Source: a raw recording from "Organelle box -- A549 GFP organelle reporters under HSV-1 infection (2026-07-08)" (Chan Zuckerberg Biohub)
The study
Live A549 human lung adenocarcinoma cells, each well carrying one GFP-tagged organelle marker, are left uninfected or given mCherry-tagged herpes simplex virus 1 (HSV-1) at MOI 3 and imaged on a spinning-disk confocal.

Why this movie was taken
It is one field of infected well B2, among 32 infected fields (wells B2, C2) and 18 uninfected control fields (wells A2, D2) with this marker. It was not chosen for what it shows. Top left: GFP-TOMM20 (mitochondrial outer membrane), the archive's maximum projection, which may not span the cells' whole depth. Top right: label-free phase, reconstructed from brightfield, one plane. Bottom left: the virus's mCherry, which fills infected cells, one plane. Bottom right: Hoechst (DNA), one plane. Seven frames, at 0, 3, 6, 9, 12, 15 and 18 h after virus was added; 0.351 µm per pixel. Cells can move, divide or detach unseen between frames. Fluorescence is reduced in size and shown at fixed contrast with gamma 0.7; the brightest parts can saturate. Bleaching, drift and focus are uncorrected. Fields of one well may overlap and are not independent replicates.

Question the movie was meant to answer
Over 18 h after virus is added, what, if anything, changes in the mitochondrial marker, cell shape, viral mCherry and nuclear DNA stain, and when?

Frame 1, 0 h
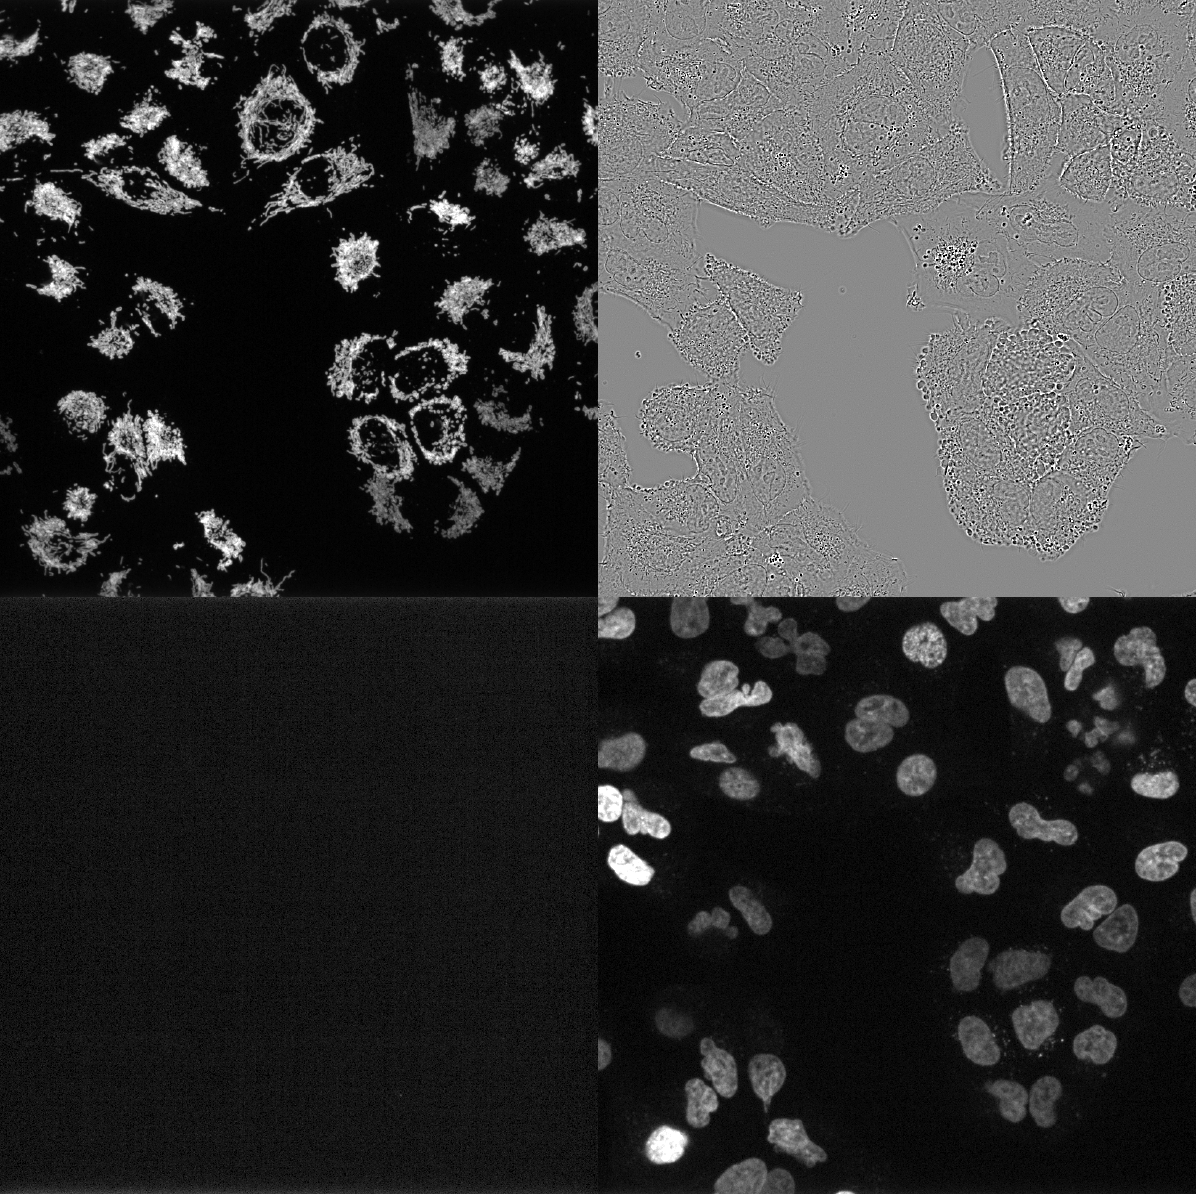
These A549 cells are flattened lung epithelial cells spread in a patchy sheet, and they are about to become hosts for HSV-1. GFP-TOMM20, a subunit of the outer-membrane import complex, marks mitochondria, which normally fuse, divide and travel on microtubules while supplying ATP and lipid intermediates. From other work, HSV-1 capsids ride microtubules to the nucleus, where viral DNA is transcribed and replicated in compartments that push host chromatin aside. The viral mCherry therefore reports viral gene expression rather than entry, and the movie asks whether mitochondria, nuclei and cell shape change with it.

At 0 h no cell shows mCherry above background, as expected before viral protein has been made; incoming virions would probably be too dim to see. Mitochondria surround the nuclei, but cells already differ: some carry long filamentous networks, others compact masses, and a tight cluster beside the open area has shorter, grainier mitochondria ringing its nuclei, with small round blebs budding along its margin. Similar blebbing, granular cells sit in an uninfected well at the same time, so this state belongs to the culture, not the virus. Most cells remain spread and attached. Hoechst shows mainly smooth oval nuclei, alongside lobed or fragmented ones and a few very bright ones. This heterogeneity precedes any detectable viral expression, so later nuclear lobing or mitochondrial clumping cannot by itself be credited to infection.

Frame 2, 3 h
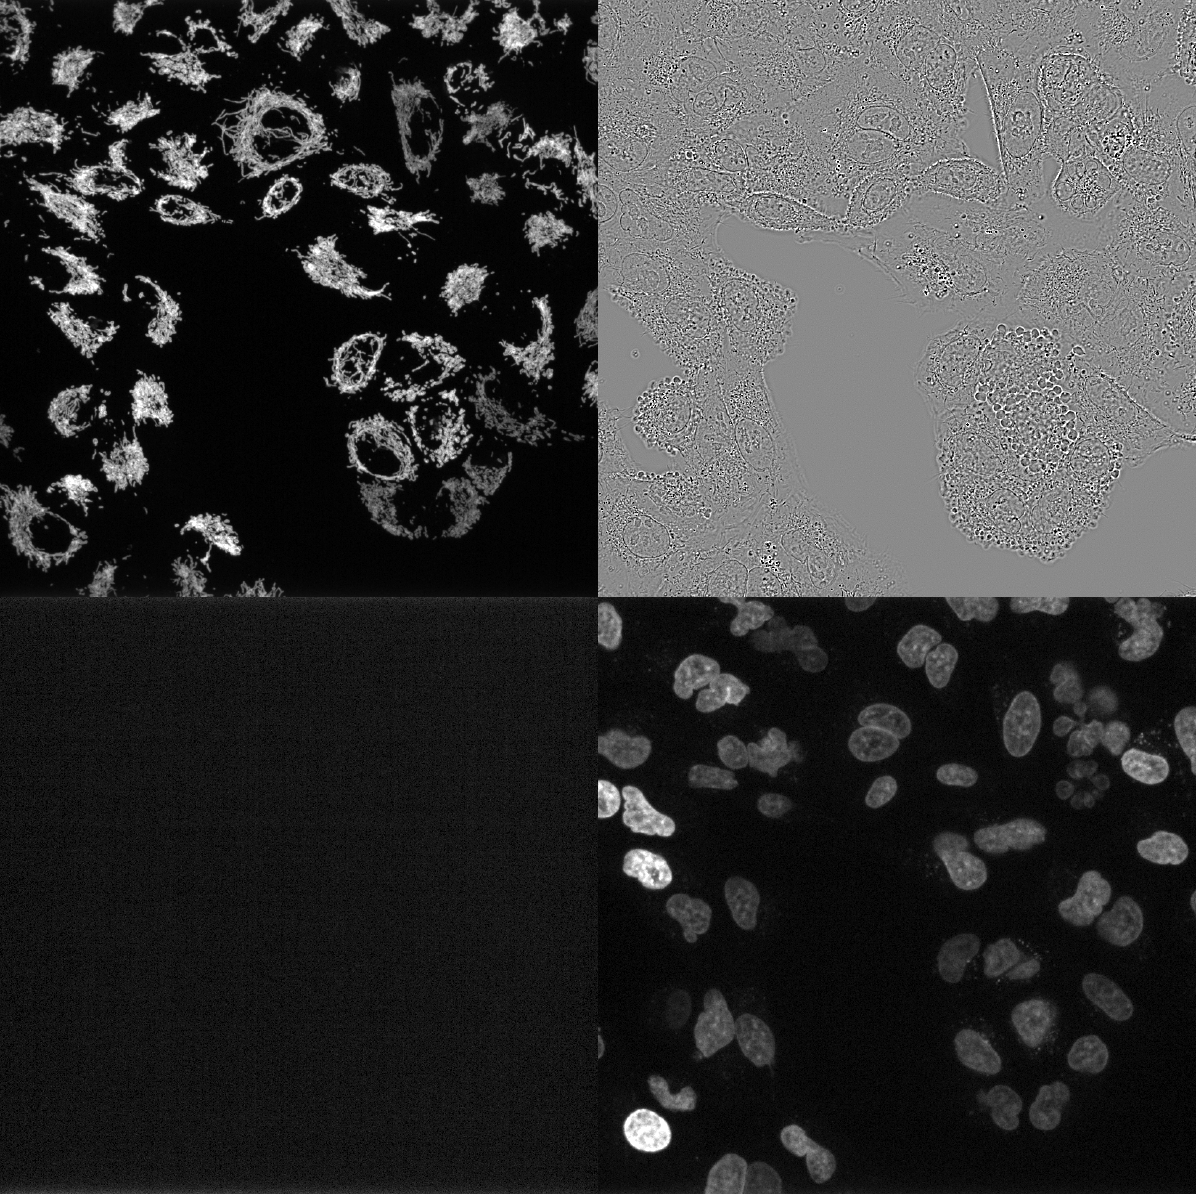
HSV-1 is still in its silent phase: no cell shows mCherry above background, so entry and early transcription may be under way, but reporter protein has not accumulated detectably. The host cells are still moving, and some are probably dividing. Along the upper edge of the open area, two elongated cells with long mitochondrial filaments are replaced by pairs of smaller cells, each with a small oval nucleus ringed by mitochondria. A coarsely speckled, possibly prophase nucleus near the top likewise gives way to two adjacent nuclei. Mitosis was not caught, so migration remains possible.

In the granular cluster, two cells' mitochondria lengthen from grains into tubular networks, suggesting that fusion now outpaces fission. Their two neighbours stay grainy while large round blebs swell along their surfaces and shared borders; one of these cells has an indented nucleus. Because the cluster was already abnormal at 0 h, local stress is a likelier explanation than viral damage. Elsewhere the TOMM20 network shifts slightly the same way, with somewhat fewer free ends per length of mitochondrion. The two other infected fields examined change similarly but three uninfected fields do not, so early fusion could be a response to the inoculum or to entering virus. Hoechst shows no chromatin pushed to the nuclear rim.

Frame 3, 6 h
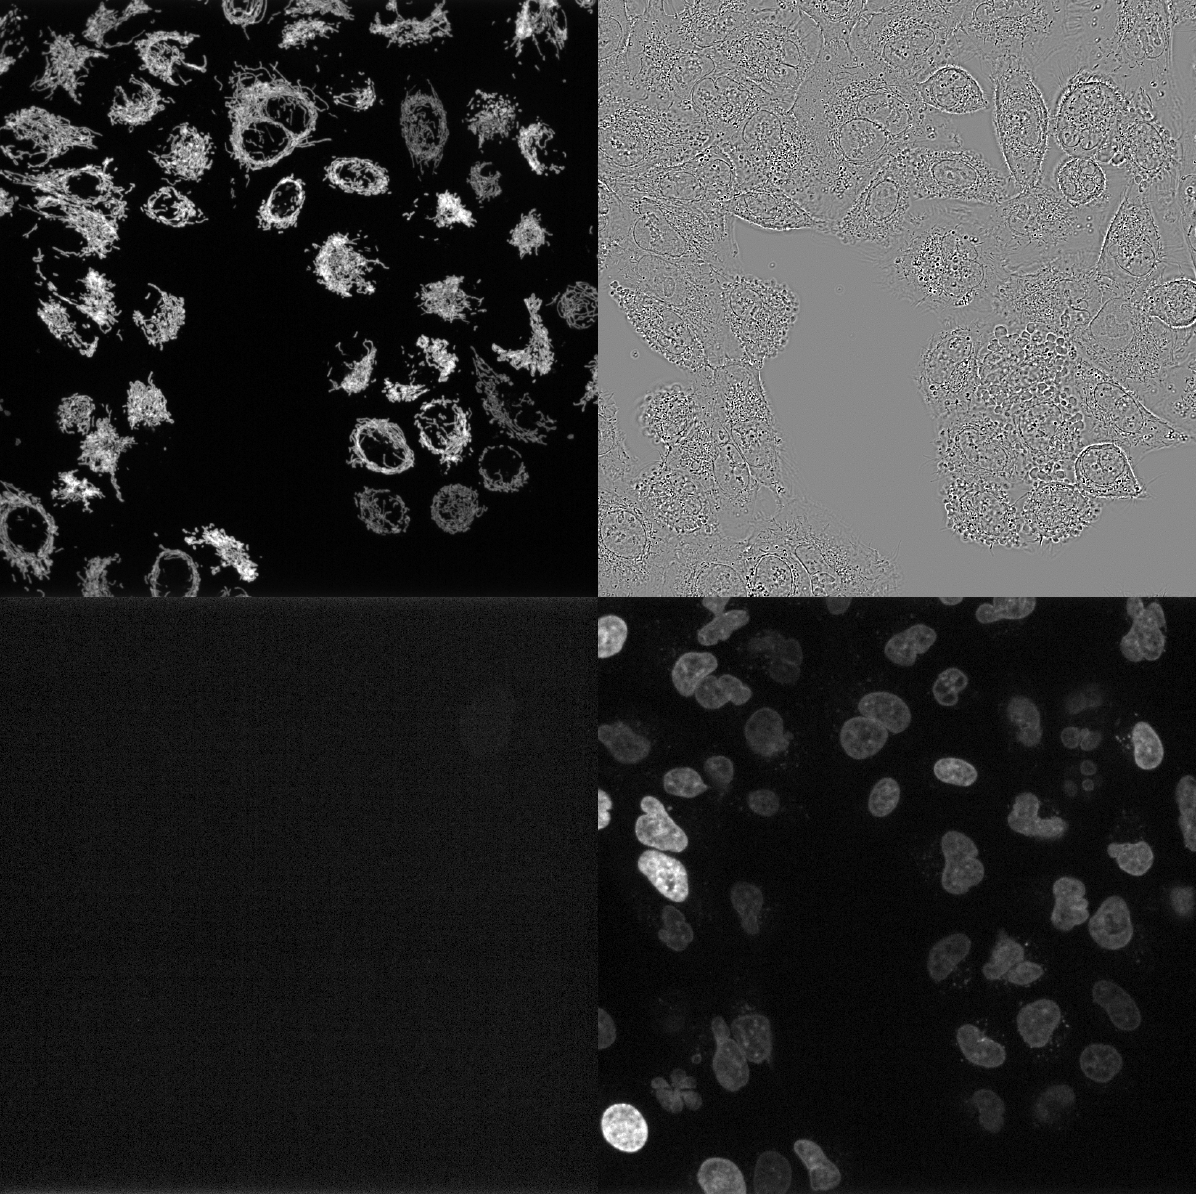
One cell has now begun making detectable viral protein: a very faint mCherry haze fills a rounded, sharply bordered cell in the crowded upper region. Its TOMM20 signal is a grainy cluster, but it overlies lobed and fragmented nuclei already present at 3 h, so infection need not have caused the nuclear abnormality. The other cells may be uninfected or simply earlier in viral expression.

Several mCherry-negative cells have also rounded or narrowed, and gaps have opened between neighbours in that region. This could be early virus-driven loss of adhesion, or ordinary motility and pre-mitotic rounding. In the granular cluster, the lower cells' broad mitochondrial crescents have become compact perinuclear networks as the cells drew apart. One formerly grainy neighbour is now more tubular, while another holds clumped patches, so mitochondria there respond cell by cell. One rounded cell's nucleus has dark, rimmed areas, possibly nucleoli, folds or early replication compartments, but Hoechst shows no general chromatin displacement.

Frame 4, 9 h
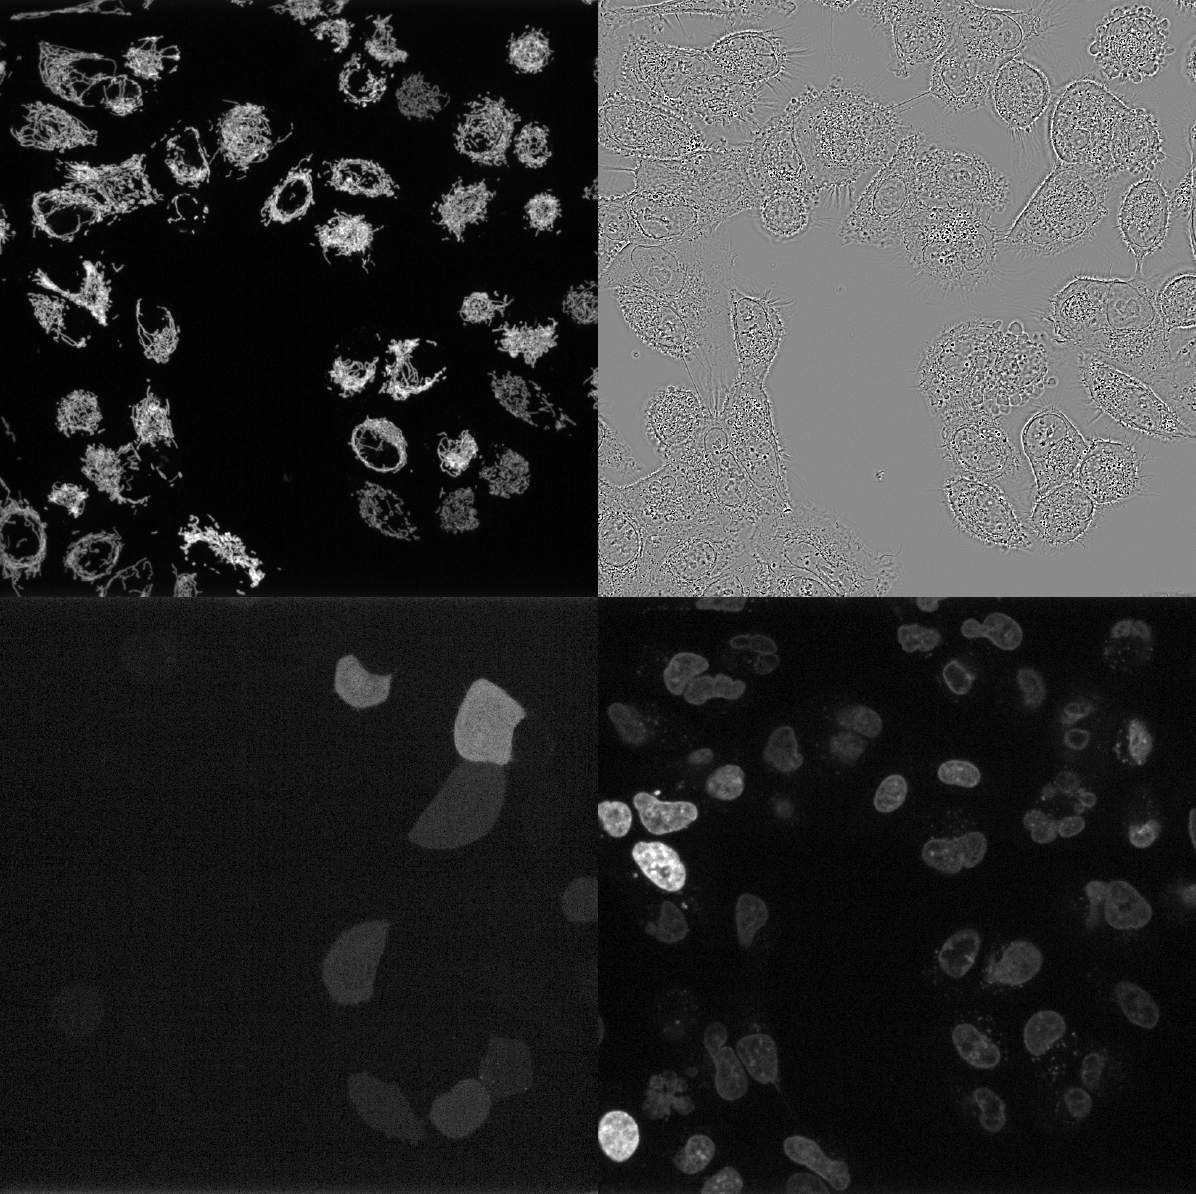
HSV-1 gene expression has now become detectable in many cells at once, though not in step. The cell that showed a faint haze at 6 h now fills strongly with mCherry, one upper cell has gone from undetectable to similar brightness, and several others, including cells of the granular cluster, are dimmer. These differences probably reflect the number of viral genomes delivered and when expression began.

The sheet is also coming apart: cells retract, round up and leave fine fibres stretched across widening gaps. Some retracting cells, including one blebbing near the top, remain mCherry-negative. Uninfected fields keep closing their gaps over the same hours, so exposure to virus probably drives the retraction, with infection still below detection in these cells.

In several mCherry-positive cells Hoechst shows darker interiors with brighter rims, consistent with replication compartments displacing chromatin, although similar patches occur in negative cells. Mitochondria are drawn in around nuclei as cells contract, but they have not broken up: long filaments are conspicuous, especially in mCherry-negative cells, and the network as a whole has fewer free ends than in uninfected fields of the same age. Short, scattered forms are limited to some cells, so detectable viral expression does not begin with a general fragmentation.

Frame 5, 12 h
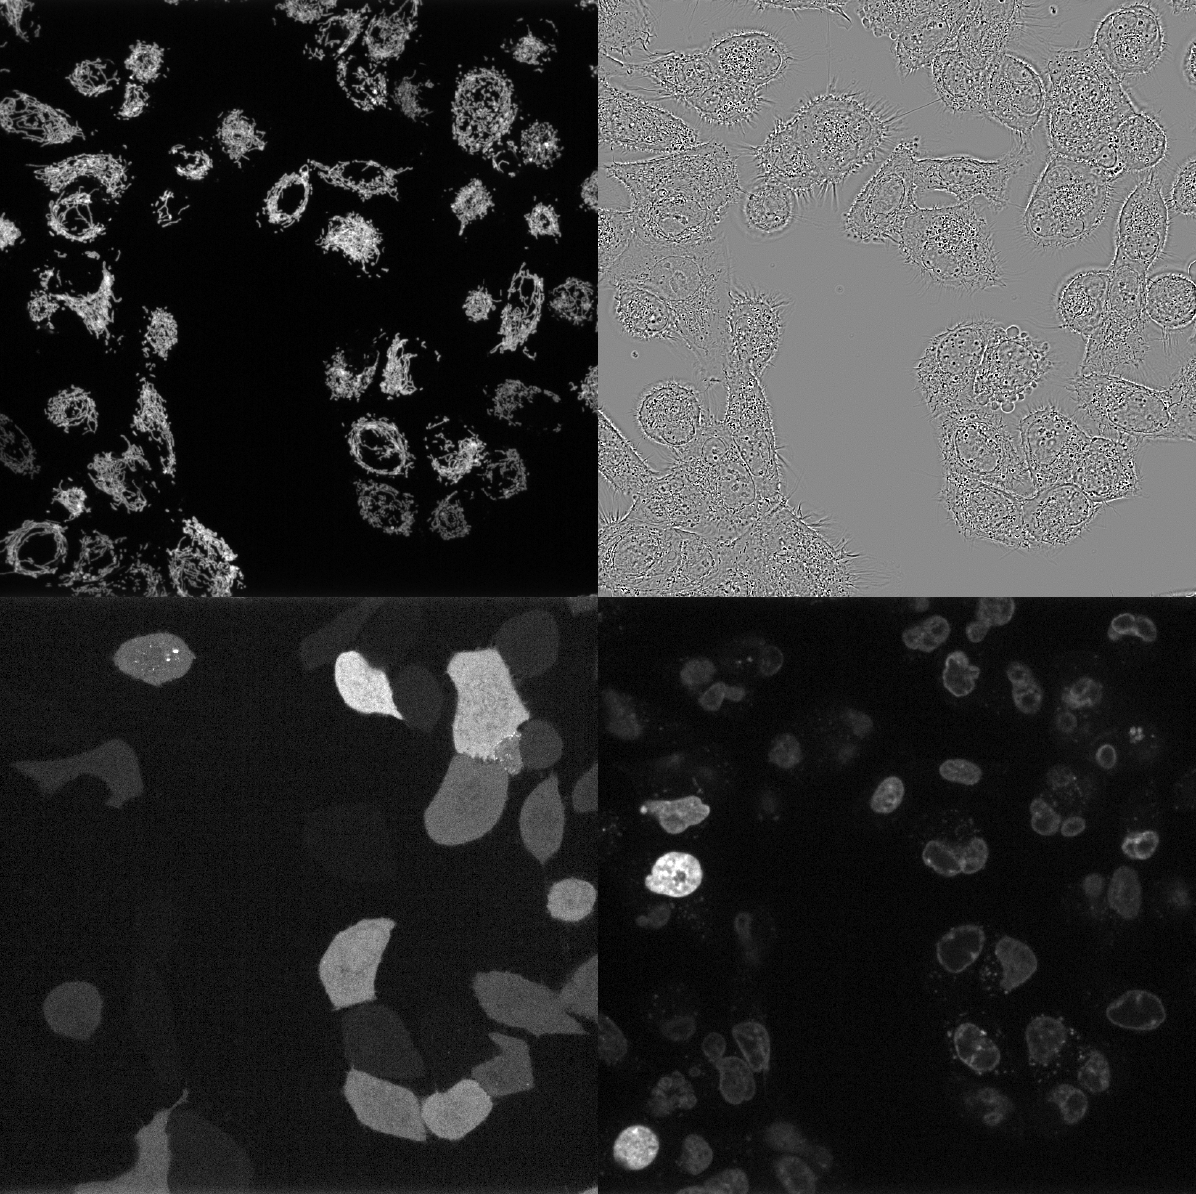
HSV-1 gene expression is now accelerating across the field. Cells already positive at 9 h brighten, the brightest nearing saturation, and many previously negative cells now carry mCherry, from faint to fairly strong. This spread in brightness still fits one inoculum with uneven onset, although secondary infection is becoming possible.

Chromatin change now tracks infection more clearly: several positive cells, including the brightest, have Hoechst thinned inside the nucleus and concentrated at its rim, and one newly positive cell's nucleus has enlarged from about 190 to 255 µm² in section. Two smooth nuclei in mCherry-negative cells, a pair that probably arose by division before 3 h, lack this pattern. Growing replication compartments are the probable cause, though DNA stain alone cannot show them. A barely positive cell beside the open area already has a hollowing nucleus, so chromatin can move before the reporter is bright.

Retraction is not a one-way collapse. The upper cell that blebbed while negative is now smooth, rounded and faintly positive, and the lower cluster has closed its gaps, whereas the blebbing granular cell remains negative. Mitochondria are shorter and more scattered in one bright cell, but tubular networks persist in others. Across the field free ends begin to rise, so the earlier elongation is starting to reverse, unevenly.

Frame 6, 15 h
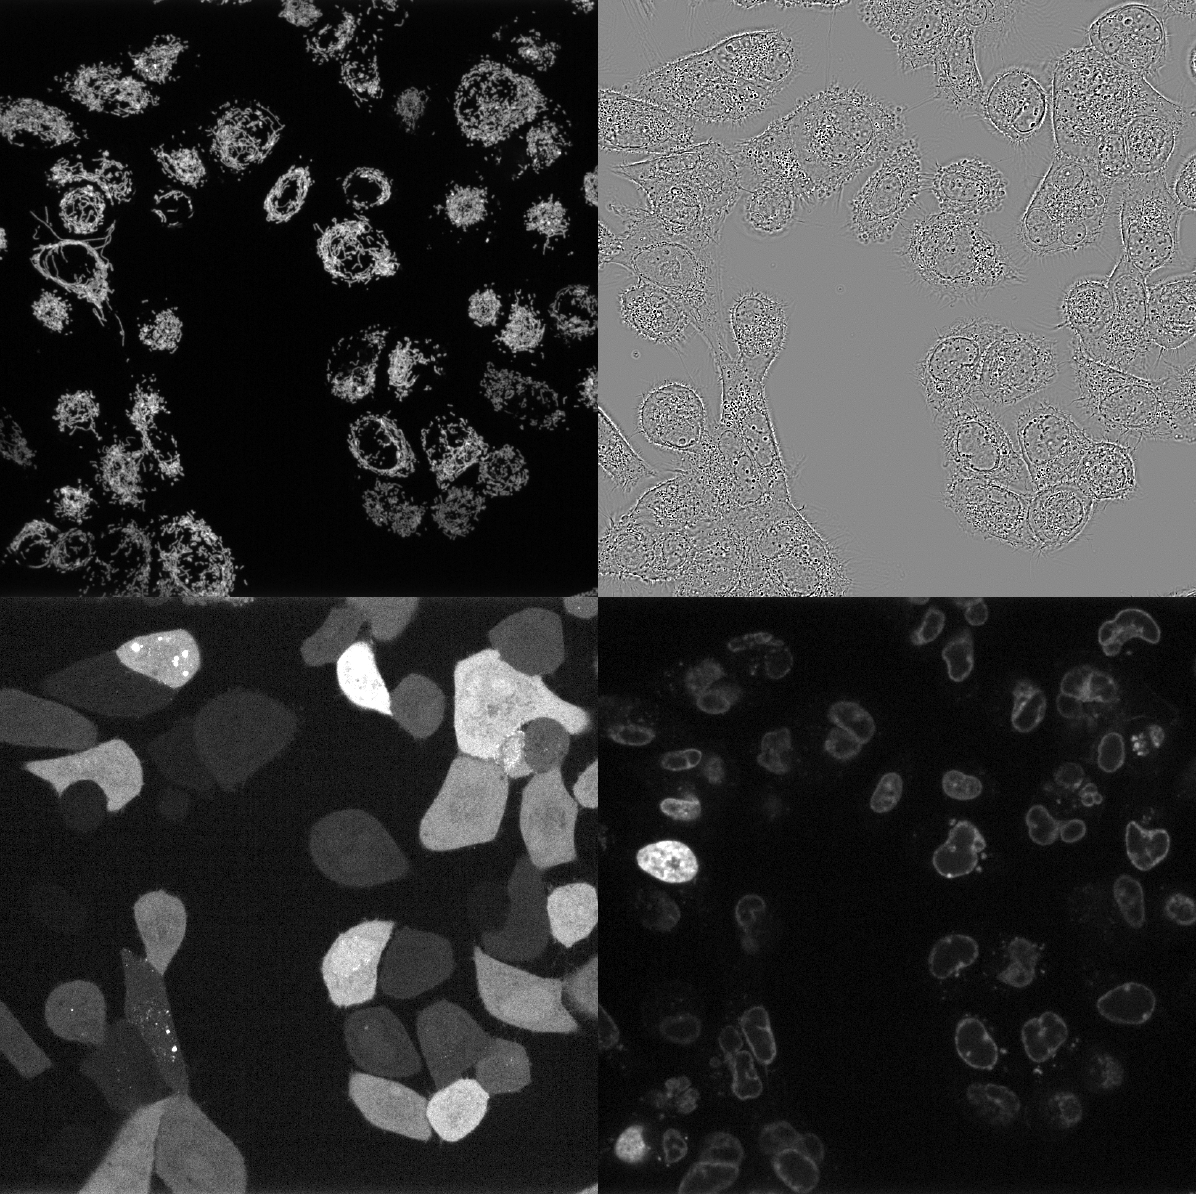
HSV-1 gene expression has now reached most of the field. Positive cells brighten further, some to saturation, and many left-side cells and the granular cell that blebbed at 12 h newly carry mCherry. That cell has smoothed out, so its blebbing was not terminal. Late onset or secondary infection could explain these cells. Bright mCherry granules enlarge in one upper cell and appear in another, probably aggregated or lysosomal reporter.

Nuclei follow the same course. Rim-concentrated Hoechst is now widespread, including a nucleus that enlarged as its cell went from barely detectable to clearly positive, consistent with expanding replication compartments.

Mitochondria now shift more broadly toward short, scattered pieces in several positive cells, suggesting more fission or less fusion. By contrast, one mCherry-negative cell keeps long TOMM20 filaments around a bright, speckled nucleus, although that unusual DNA stain makes it an imperfect control. Better internal controls are the two small cells of the pair seen since 3 h: both remain mCherry-negative, with small nuclei lacking the rim pattern and mitochondria in compact rings. One of them has nevertheless rounded, so contraction is not specific to detectable expression and may spread from infected neighbours. Most cells remain attached.

